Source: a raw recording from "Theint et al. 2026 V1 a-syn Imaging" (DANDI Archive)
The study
Thy1-jRGECO1a mice were injected in primary visual cortex (V1) with alpha-synuclein pre-formed fibrils, which seed aggregates like those of Lewy body dementias, or with a control solution. They were imaged awake through a cranial window over the following months, at rest and during visual stimulation.

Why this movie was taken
It is one of many recordings collected to compare spontaneous and visually evoked activity between groups and over time. Mouse 307, awake and head-fixed before a black screen, 4 months after injection; the file does not say which injection it received. Two-photon imaging, upper layers of V1, 200 µm deep. jRGECO1a brightens in neurons and their processes when they fire; it does not report aggregates. Left: fluorescence, fixed contrast. Right: the same field as rise above each pixel's 30th percentile in this clip, black 0% to white +70%; its faint flickering grain is photon noise. It is a 59.6 s excerpt, 150 frames, 0.4 s apart, each averaging four raw frames taken at 10 Hz, so faster changes are blurred. Frames are rigidly aligned; motion in depth remains. Bleaching is not corrected. Pixels are 1.1 µm; orientation may be rotated or mirrored. No stimulus times are given.

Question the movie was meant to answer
Without patterned visual stimulation, which neurons in this field change in fluorescence, how often, and are they active separately or together?

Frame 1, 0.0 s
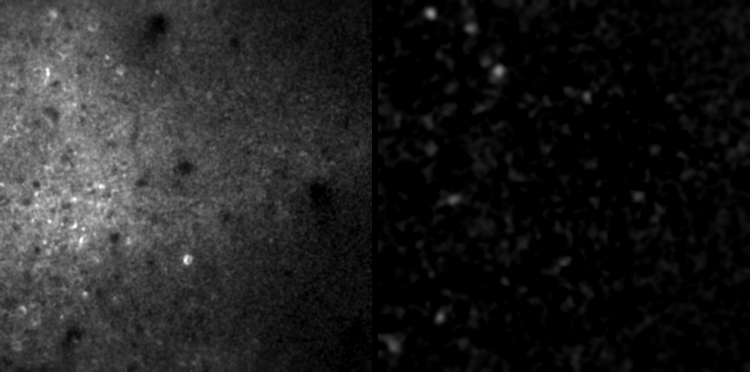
This is a plane through the upper layers of awake mouse visual cortex, probably layer 2/3, where Thy1 drives jRGECO1a mainly in excitatory pyramidal neurons. When a neuron fires, calcium enters through voltage-gated channels, binds the indicator and brightens it; pumps and buffers then clear the calcium within a few tenths of a second (half-decay 0.1–0.2 s in layer 2/3 of anesthetized Thy1-jRGECO1a mice, PMC6181368), so a brief burst can appear and vanish between two frames. The diffuse glow is neuropil, the mesh of dendrites and axons around the somata. Several somata appear as rings because the indicator stays out of the nucleus. Small dark holes are probably unlabelled cells or nuclei, and the larger ones are probably vessels.

With no patterned stimulus, firing should reflect recurrent cortical input and the animal's arousal. The recording asks which cells fire, how often, and whether together, which seeded alpha-synuclein could alter; this mouse's injection is unknown.

At this moment activity is sparse. A few compact, soma-sized spots stand above their own baseline, the strongest coinciding with a faint ring-shaped cell, while the neuropil shows no shared rise. One isolated cell is very bright in raw fluorescence yet barely elevated, so its brightness more likely reflects high expression, high resting calcium or accumulated indicator than a current burst. A single frame cannot show whether the elevated cells are rising or decaying.

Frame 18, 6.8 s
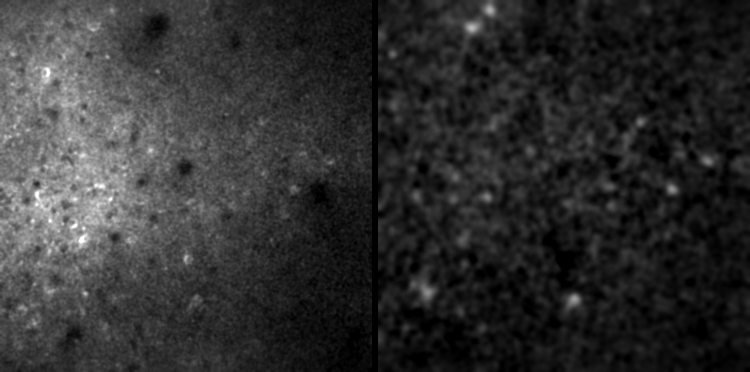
Individual neurons fire in brief, strong bouts against a mostly quiet network. On the brighter side one soma goes beyond the display limit at 0.8 s and is still strong at 1.2 s, when a second below it goes beyond the limit and stays there to 1.6 s; both are lost by 2.4 s. They overlap but start 0.4 s apart. Another flares at 3.6 s. From 5.2 s a fourth stays near or beyond the limit for about a second, joined at 5.6 s by a weaker adjacent soma. That spell outlasts the indicator's decay, so the cell probably fired repeatedly, while the flashes elsewhere look like short bursts. Most labelled cells join none of these, so this is sparse, overlapping firing and not a population event.

A weak, diffuse rise at 4.4 s and again now, to about 9% above the field's usual brightness, could be neuropil input linked to arousal. The persistently bright cell has dimmed by about 40% since 5.2 s as faint rings appear elsewhere, which suggests a slight depth shift. It was already dimming at 6.0 s, when the neuropil was silent, so the shift alone is unlikely to make the rise, but the weak new spots are not secure evidence of firing.

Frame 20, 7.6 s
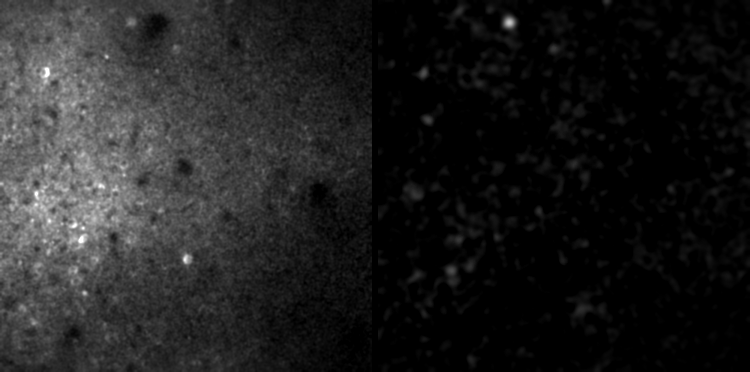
One neuron beside the large vessel probably fires now: its soma is faintly raised at 7.2 s and stands out strongly at 7.6 s, while other spots fade and the neuropil is quiet. Spikes in that cell would load it with calcium faster than it can be cleared. It brightens largely alone, again favouring sparse, separate firing over a population event.

The earlier diffuse rise has collapsed in under a second. Over the same interval the persistently bright cell regains its brightness and the faint rings seen at 6.8 s disappear, so the tissue has probably moved back to its usual depth. This supports reading that cell's dimming as movement. Because it began to dim while the neuropil was still silent, displacement does not by itself account for the diffuse rise; an arousal-linked input accompanying a small body movement could produce both.

Two somata on the brighter side peak together at 7.2 s and are already fading. Because they appeared as the plane was resettling, their coincidence is weak evidence of shared firing.

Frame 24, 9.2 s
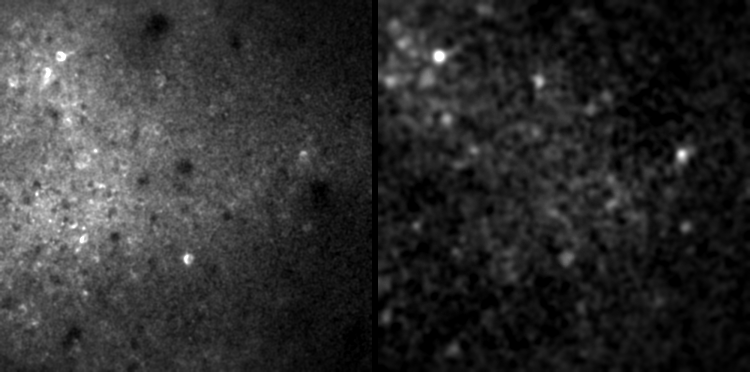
Several neurons rise together at 9.2 s, after about 1.5 s of small, scattered activity. The neuron beside the large vessel has faded by 8.0 s and is lost in the background by 8.4 s, consistent with a brief burst followed by calcium clearance. A close pair brightens at 8.0 s; one member lingers weakly to 8.4 s. Different cells, including the persistently bright one, are modestly raised at 8.8 s.

Within the next 0.4 s, a ring-shaped soma on the brighter side goes beyond the display limit, with a thin process, probably a dendrite, visible beside it. A distant cell near another vessel and a few others rise too, over a diffuse increase to about 9% above the field's usual brightness. Shared arousal-linked input could produce this.

The persistently bright cell hardly changes, unlike at 6.8 s, so the plane is probably close to its usual depth. Another bright cell turns from compact to elongated, which a small shift or an adjoining soma becoming active could cause. The group is small and seen in one frame, so it is a candidate for shared firing, not yet an established population event.

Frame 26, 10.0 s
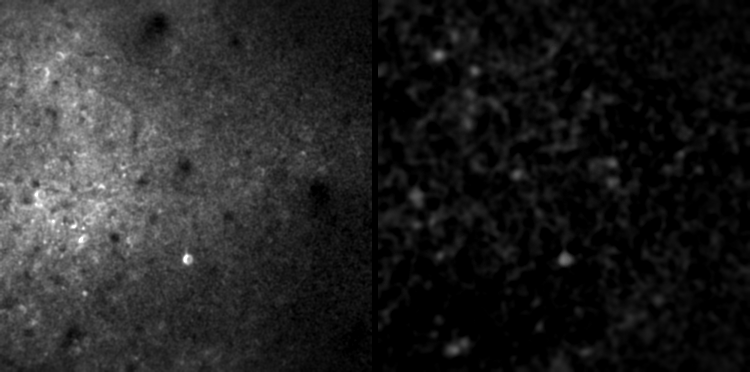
The group of neurons that rose at 9.2 s falls quiet again, cell by cell, within about 0.8 s. The strongest, ring-shaped soma fades in steps, still well raised at 9.6 s and weak by 10.0 s, as expected if its firing tapered off and pumps cleared its calcium. The distant cell near the vessel follows a similar course, while several weaker partners are largely gone by 9.6 s.

The diffuse neuropil rise has mostly subsided by 9.6 s, while the ring-shaped cell outlasts it. The persistently bright cell keeps the same brightness from 9.2 to 10.0 s, so the plane has probably stayed in place. That makes the decays real losses of calcium and a brief shared input, perhaps arousal-linked, more plausible, although one episode cannot prove it.

A few other spots peak at 9.6 s, including one beside a lower vessel, where tissue movement could mimic activity. The persistently bright cell stays modestly raised, without a clear burst.

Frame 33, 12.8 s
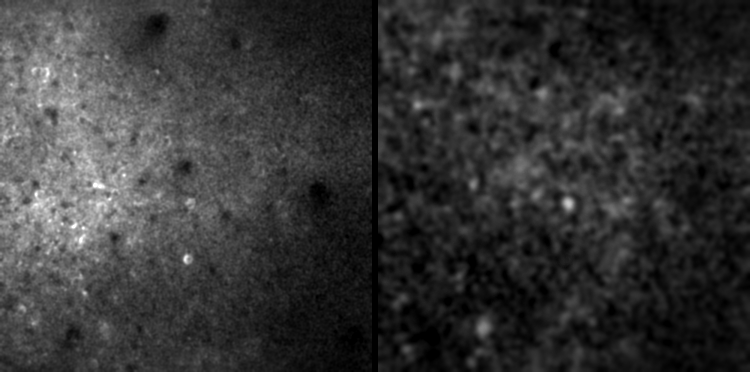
Small sets of neurons appear to take turns, but over an unstable background. One soma rises alone at 10.4 s; at 10.8 s at least four scattered somata, two visible as rings, stand out together, and most of that signal is gone by 11.2 s. The neuropil falls as they brighten, so no field-wide input accompanies them. Brief firing of a small subset is plausible, but the persistently bright cell dims just then, so a depth shift could have brought some rings into the plane.

A close pair of spots on the dimmer side is raised at 12.0 s and gone by 12.4 s. At 12.8 s one soma above the persistently bright cell rises sharply, probably a fresh burst. Another, near the lower vessel, stays raised from 12.0 to 12.8 s, suggesting more sustained firing or movement.

The diffuse signal climbs, drops and climbs again at 0.4 s steps, unevenly across the field, reaching about 13% above its usual level. The persistently bright cell does not follow it: it is bright at 12.0 s but equally dimmed at 12.4 and 12.8 s, in the trough and at the peak. Depth movement alone is therefore a poor explanation, and shared input to the neuropil, perhaps arousal-linked, is more likely.

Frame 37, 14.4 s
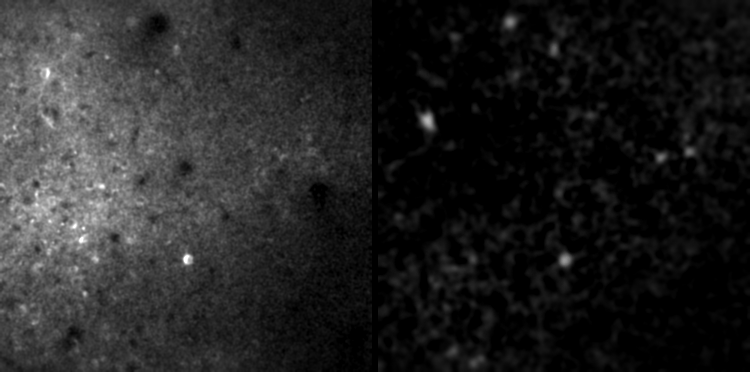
The neurons swap active sets again, this time as the neuropil falls quiet. The soma above the persistently bright cell weakens at 13.2 s and has lost its signal by 13.6 s, and the soma near the lower vessel is gone by 13.2 s, so the latter's raised spell has ended. At 14.0 s another set stands out. Its strongest member is the soma beside the large top vessel, the same cell that fired at 7.6 s; still raised at 14.4 s, it is the best candidate for real activity, a second bout. A weaker soma near it and a pair toward the dimmer side also appear.

A soma on the brighter side strengthens through 14.4 s, with a thin curved process below it, perhaps its dendrite. It stood out earlier, at 0.4, 5.2, 7.2 and 8.8 s, when the persistently bright cell was bright, and it does so now as that cell recovers from its dip at 13.2–13.6 s. A return to the usual depth therefore explains it better than a burst.

The diffuse signal lasts until 13.6 s, then mostly drains away by 14.4 s. With the plane resettling, the shared onset at 14.0 s is weak evidence for coordinated firing.

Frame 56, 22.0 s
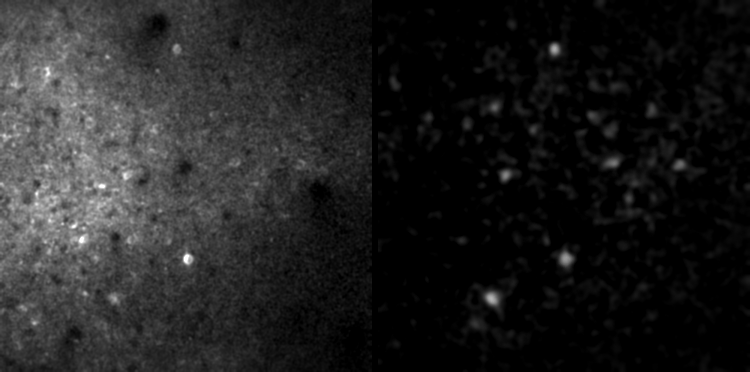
Individual neurons now differ in firing pattern: one appears sustained, others recurrent. The soma just above the persistently bright cell goes to the limit at 15.2 s, peaks again at 16.4 and 18.0 s, and fades after 18.4 s. A spell of over three seconds with repeated peaks means repeated firing, since the indicator falls within a few tenths of a second. A soma above the lower vessel is raised at 16.8, 18.8–19.2 and 22.0 s, each for one or two samples, suggesting three short bouts. Its company changes: the sustained neighbour the first time, then a soma above the central vessel that goes beyond the limit at 18.8 s and is raised again to 20.4 s. The upper neuron of the first pair, last strong at 0.8–1.2 s, fires again at 21.2 s, overlapping another soma raised at 20.8–21.2 s. Staggered timing favours overlapping but largely separate firing.

The ring-shaped cell near the top vessel returns at 18.8, 20.8 and 22.0 s, when the persistently bright cell is near its brightest, so a shift of plane probably accounts for much of it. The neuropil rises diffusely at 15.2 s and is quiet by 16.4 s, so the two strong somata at 16.8 s need no field-wide input.

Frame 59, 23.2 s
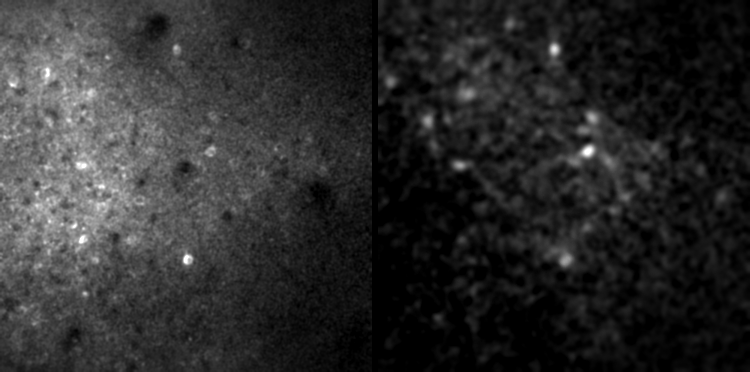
Several neurons brighten together at 23.2 s, along with neuropil, after about a second of sparse activity. The strongest is a ring-shaped soma beside the central vessel, inconspicuous 0.4 s earlier; two weaker spots just above it and a soma on the brighter side rise with it. Thin lines near these somata are probably dendrites, whose calcium could reflect back-propagating spikes or synaptic input. The diffuse rise is strongest in the upper half. A shared input, perhaps arousal-linked, is plausible. The persistently bright cell stays bright, but new rings appear, so one frame cannot exclude a depth shift.

Before this, two somata on the brighter side take turns, one at 22.4 s, the other at 22.8 s. The second, and the ring-shaped cell near the top vessel that stays raised throughout, are cells that tend to stand out when the persistently bright cell is brightest, as it is now; a favourable depth could explain both without a burst.

The soma above the lower vessel loses nearly all its signal by 22.4 s while the persistently bright cell barely changes. With an indicator that halves in 0.1–0.2 s in these mice (PMC6181368), that is an ordinary end to a brief bout.

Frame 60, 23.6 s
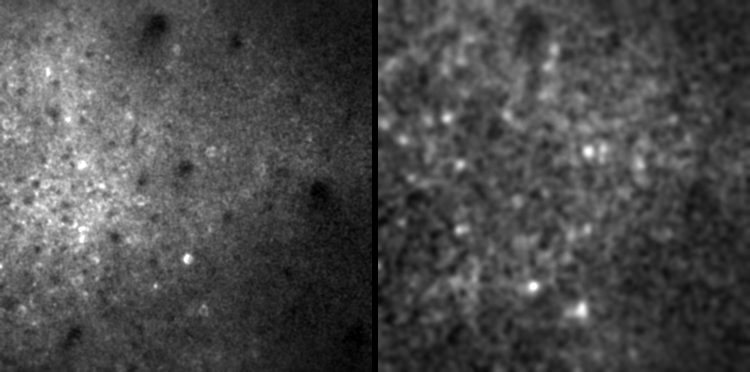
The neuropil brightens across almost the whole field, to nearly 30% above its usual level and far beyond any earlier rise, extending the increase that was strongest in the upper half at 23.2 s, while the set of visible somata changes. A broad, perhaps arousal-linked input to many dendrites and axons is the likeliest cause; in other work, stimulus-independent neuropil signals in mouse V1 were coherent over at least 200 µm (PMC5519560). The tissue also begins to shift depth: the ring-shaped cell near the top vessel almost vanishes from raw fluorescence within 0.4 s and several vessels sharpen, although the persistently bright cell stays bright. A small shift changes which somata are in the plane but should hardly brighten the whole field, and at 6.0 s a shift that dimmed the persistently bright cell left the neuropil silent. Movement is therefore unlikely to be the main source, though arousal may drive both.

Two structures below the persistently bright cell, a compact spot and a faint ring-shaped soma, now stand out strongly, but they newly enter view in raw fluorescence and may be displaced into the plane rather than firing. The soma beside the central vessel remains raised across both samples although its ring is fainter, making it the best candidate for a real burst. The two weaker spots above it have faded into the neuropil.

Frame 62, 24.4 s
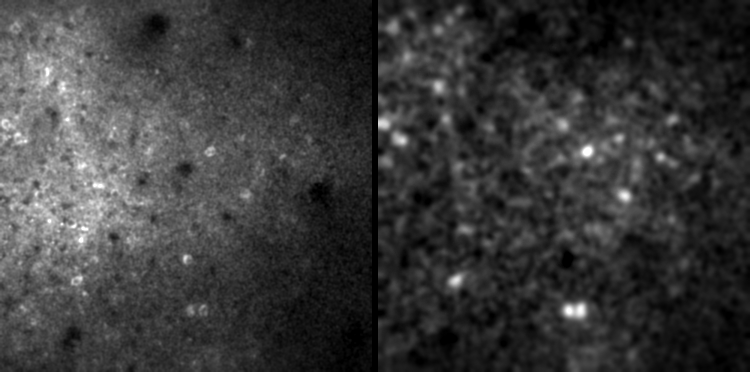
A few neurons stay bright or brighten as the broad neuropil rise drains away, so local firing no longer tracks the diffuse signal. The neuropil weakens at 24.0 s and falls further by 24.4 s, most clearly around the top vessel, as expected if a shared input ended. The soma beside the central vessel dips until 24.0 s, then recovers strongly. Raised since 23.2 s, it far outlasts a single short burst and has probably fired repeatedly. Below the persistently bright cell, the ring-shaped soma gains an adjacent partner, and both are strong by 24.4 s. Two ring-shaped somata at the edge of the brighter side are very strong from 24.0 s, and two others, one on each side of the field, stand out at 24.4 s.

Depth remains unsteady: the central soma's ring sharpens, new rings appear and the persistently bright cell shrinks and dims by about a quarter. The late brightenings are therefore only candidates for firing, and the pair's shared rise does not show coupling. The compact spot seen at 23.6 s disappears within 0.4 s, which either a brief burst or displacement could cause.

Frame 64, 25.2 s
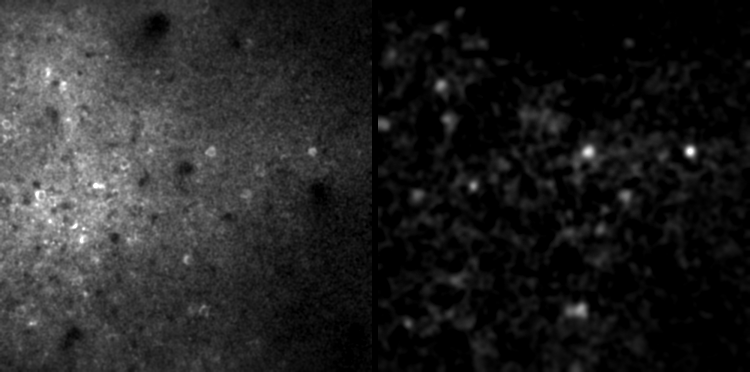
A neuron on the dimmer side, above the large vessel, probably starts firing as most others quieten. Its soma is inconspicuous at 24.4 s, clearly raised at 24.8 s and very strong at 25.2 s, a stepwise rise that calcium loading by repeated spikes would produce. The soma beside the central vessel stays strong until 24.8 s and weakens only slightly by 25.2 s, so its raised spell now spans about two seconds, supporting repeated firing.

The adjacent pair below the persistently bright cell fades over 0.8 s, one member to about half and the other less. That is slower than the indicator alone would decay, so firing probably tapers off rather than stopping at once. The neuropil sinks further, so the new cell's rise needs no field-wide input.

The plane keeps moving away: the persistently bright cell has lost nearly half its brightness since 23.6 s, which could also shape the pair's decay. The ring-shaped soma above the lower vessel largely fades from raw fluorescence by 24.8 s; a brief burst or displacement would do this equally well. The new cell also emerges in raw fluorescence, so movement may contribute there too.

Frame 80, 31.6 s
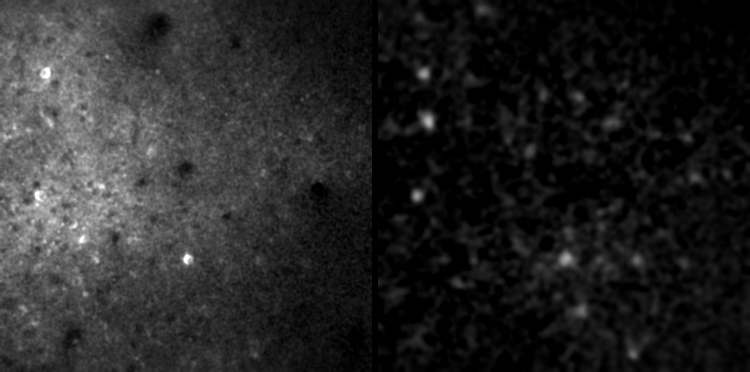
One neuron on the brighter side goes through the clearest bursts of this interval; it is the cell that was sustained from 5.2 to 6.0 s. Its soma is weak at 27.2 s, strong at 28.4 s and beyond the display limit at 29.6 s, filling its former ring in raw fluorescence. It is weak by 30.4 s, strong again at 31.2 s and moderately raised at 31.6 s. Repeated spikes probably reload its calcium, and pumps clear it between bouts. The persistently bright cell is similarly dim at 28.4 and 30.4 s while this neuron differs greatly, so movement alone is an unlikely cause. The upper neuron of the first pair fires again too, beyond the limit at 27.6 s.

The soma beside the central vessel stays raised at 26.4 s and is quiet by 27.2 s, ending a spell of about three seconds. The cell above the large vessel fades by 26.0 s. The persistently bright cell stays dimmed from 24.8 to 30.8 s, so both fell silent within a lasting displacement, not because the plane returned. The neuropil is near its usual level throughout, so the displaced plane does not itself brighten it, which supports reading the 23.6 s rise as input.

At 31.6 s two soma-sized spots above the bursting neuron brighten as the persistently bright cell regains its brightness, so returning depth may account for much of this coincidence.

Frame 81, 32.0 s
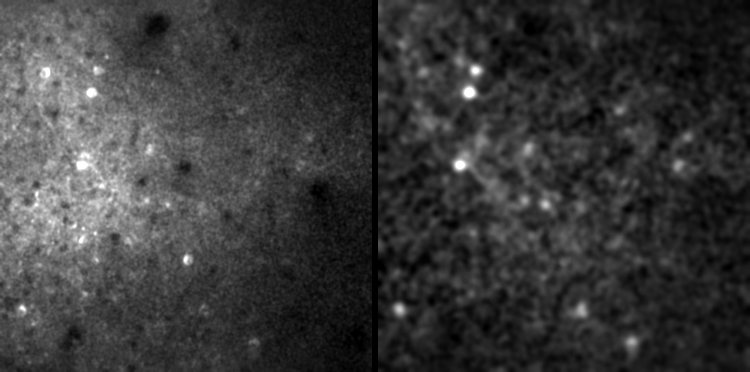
A new set of neurons replaces the active set within 0.4 s, probably mainly through real firing. On the brighter side, a close pair of somata and a third below them were inconspicuous at 31.6 s and now stand out very strongly. The third has thin oblique processes leading away from it, probably dendrites, whose calcium could come from back-propagating spikes or synaptic input. About ten to a dozen sites switch on in this one frame, more than independent timing would usually produce, and the neuropil rises to about 16% above its usual level. This is the best evidence so far for a shared input, perhaps arousal-linked, recruiting a small subset, although most labelled cells do not join.

The persistently bright cell dims only slightly, becoming more ring-like, so the plane has moved a little and may have helped some somata into view. The previously bursting neuron and the two spots above it lose much of their signal together. With the indicator's fast decay the neuron may simply have stopped firing, while the spots, which rose as depth returned at 31.6 s, may follow the plane. Two somata near the lower edge stay raised through the switch.

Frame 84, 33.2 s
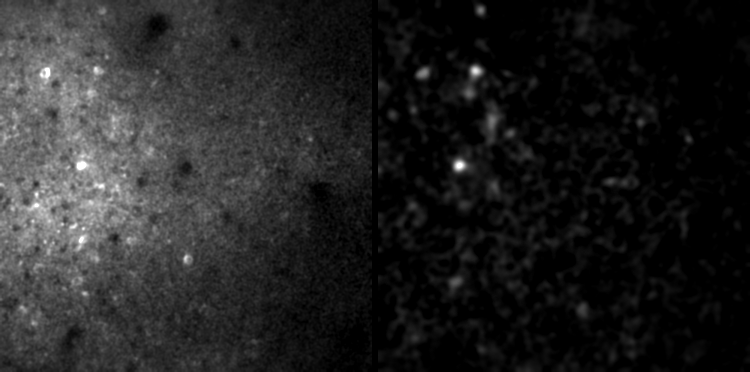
The active neurons drop out one by one while neuropil activity collapses, so their decays do not move as one population. The upper soma of the close pair stays strong to 32.8 s and is still raised at 33.2 s; its neighbour stays beyond the limit to 32.4 s, weakens, and is nearly gone by 33.2 s. The third soma stays strong throughout, outlasting the neuropil rise, so renewed spiking probably sustains its calcium.

An adjacent soma brightens beside the third at 32.4 s and vanishes by 32.8 s. The thin oblique processes converge near it and fade with it, so they may be its dendrites rather than the third soma's, as I suggested earlier. So abrupt a loss is what this fast indicator shows when a brief burst ends.

A ring-shaped soma beside the pair, on the side away from the dimmer field, is a ring at 32.0 s, fills in from 32.4 s, peaks at 32.8 s and is a ring again by 33.2 s. The persistently bright cell dims over this time, and this soma, if anything, looks brighter when that cell is bright, so a burst explains it better than displacement.

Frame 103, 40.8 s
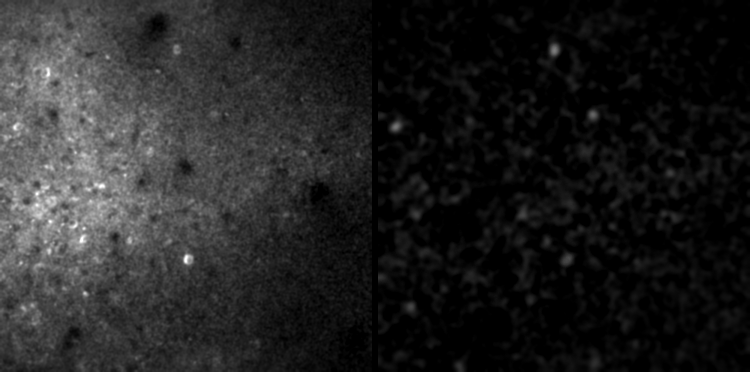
Neurons on the brighter side hand over activity one after another, then the field becomes sparse. The third soma loses its compact signal by 34.4 s; a neighbour above it, the upper neuron of the first pair at 0.8–1.2 s, is beyond the display limit from 34.0 to 35.2 s, weak at 35.6 s and briefly raised again at 36.4 s. The ring-shaped soma that filled in at 32.8 s does so again at 34.8 s and, beyond the limit, at 37.6 s. A triangular soma, shaped like a pyramidal cell, is strong at 36.8 s, beyond the limit at 38.0–38.4 s, and has almost lost its signal by 39.6 s. The upper soma of the close pair is raised again from 36.0 to 38.0 s. Several cells here are therefore recurrent. At 40.0 s the soma above the persistently bright cell, sustained from 15.2 s, flares again with two others.

The neuropil drops almost everywhere at 35.6 s, to about 15% below its usual level, rises broadly by 38.4 s and is quieter by 39.6 s. Loss and return of arousal-linked input could do this. The persistently bright cell is dimmed in both the drop and the rise, so depth alone cannot account for them.

Three scattered somata, one beside the top vessel, stand out at 39.6 and 40.8 s in quiet neuropil. The persistently bright cell is brighter at those times than between them, so a depth change may have brought them into view.

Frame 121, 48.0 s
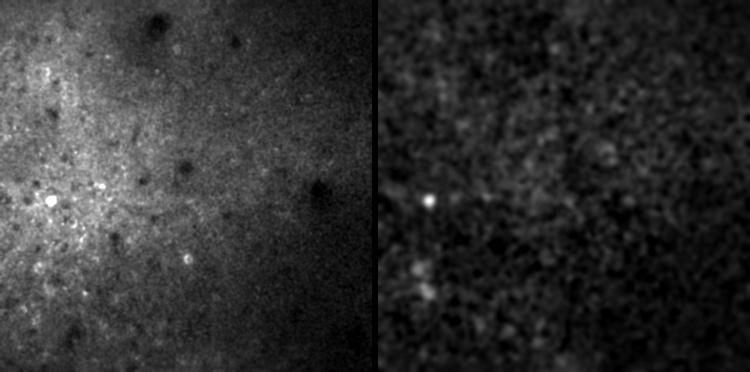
At least four neurons on the brighter side fire strongly one after another. One soma goes beyond the display limit at 44.4 s and has lost its signal by 45.6 s. The ring-shaped cell above it, which filled in at 32.8 and 37.6 s, is clearly raised at 45.2 s and beyond the limit at 45.6 s; it is moderately raised to 46.8 s and back to a faint ring by 48.0 s. It stays in view before and after and starts to rise while the persistently bright cell is dim, so repeated spikes explain it better than movement. As it fades, the upper neuron of the first pair flashes beyond the limit at 46.0 s alone. A further soma reaches the limit at 48.0 s, inconspicuous at 46.8 s.

The neuropil is silent at 42.0 and 45.6 s, so the ring-shaped cell's burst needs no field-wide input. It rises again by 46.4 s while the persistently bright cell dims, so movement may mix with arousal-linked input. Two somata near that cell stand out at 43.2 s. One is the recurrent cell last active at 40.0–40.4 s, and the other stays raised to 44.0 s while the persistently bright cell is nearly steady, so bursts are more likely than displacement.

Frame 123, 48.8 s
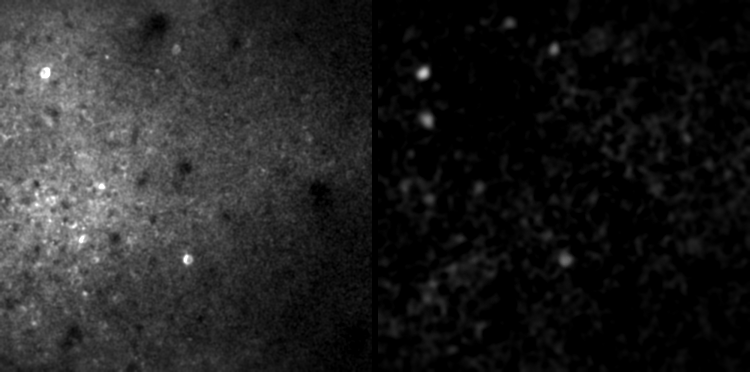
Activity passes within 0.4 s from one neuron to another on the brighter side, while neuropil signal collapses. The recurrent cell that burst at 45.6 s, a faint ring at 48.0 s, fills in beyond the display limit at 48.4 s and is only slightly weaker at 48.8 s. Because its ring was already in view, rapid calcium loading by a burst is the likeliest cause, although the plane returns at the same moment and may add to it. A neighbour just below rises at the same time. That neighbour tends to brighten when the persistently bright cell does, including at 14.0–14.8 and 22.8 s when the recurrent cell was not bursting, so depth explains this pairing better than shared input.

The soma that was at the limit at 48.0 s drops to a weak signal by 48.4 s, as expected with this fast indicator if its burst had just ended. The persistently bright cell brightens from its ring-like state and is modestly raised just then, which fits returning depth. The neuropil collapse may combine loss of arousal-linked input with that movement. Weak spots near the top vessels remain only candidates for firing.

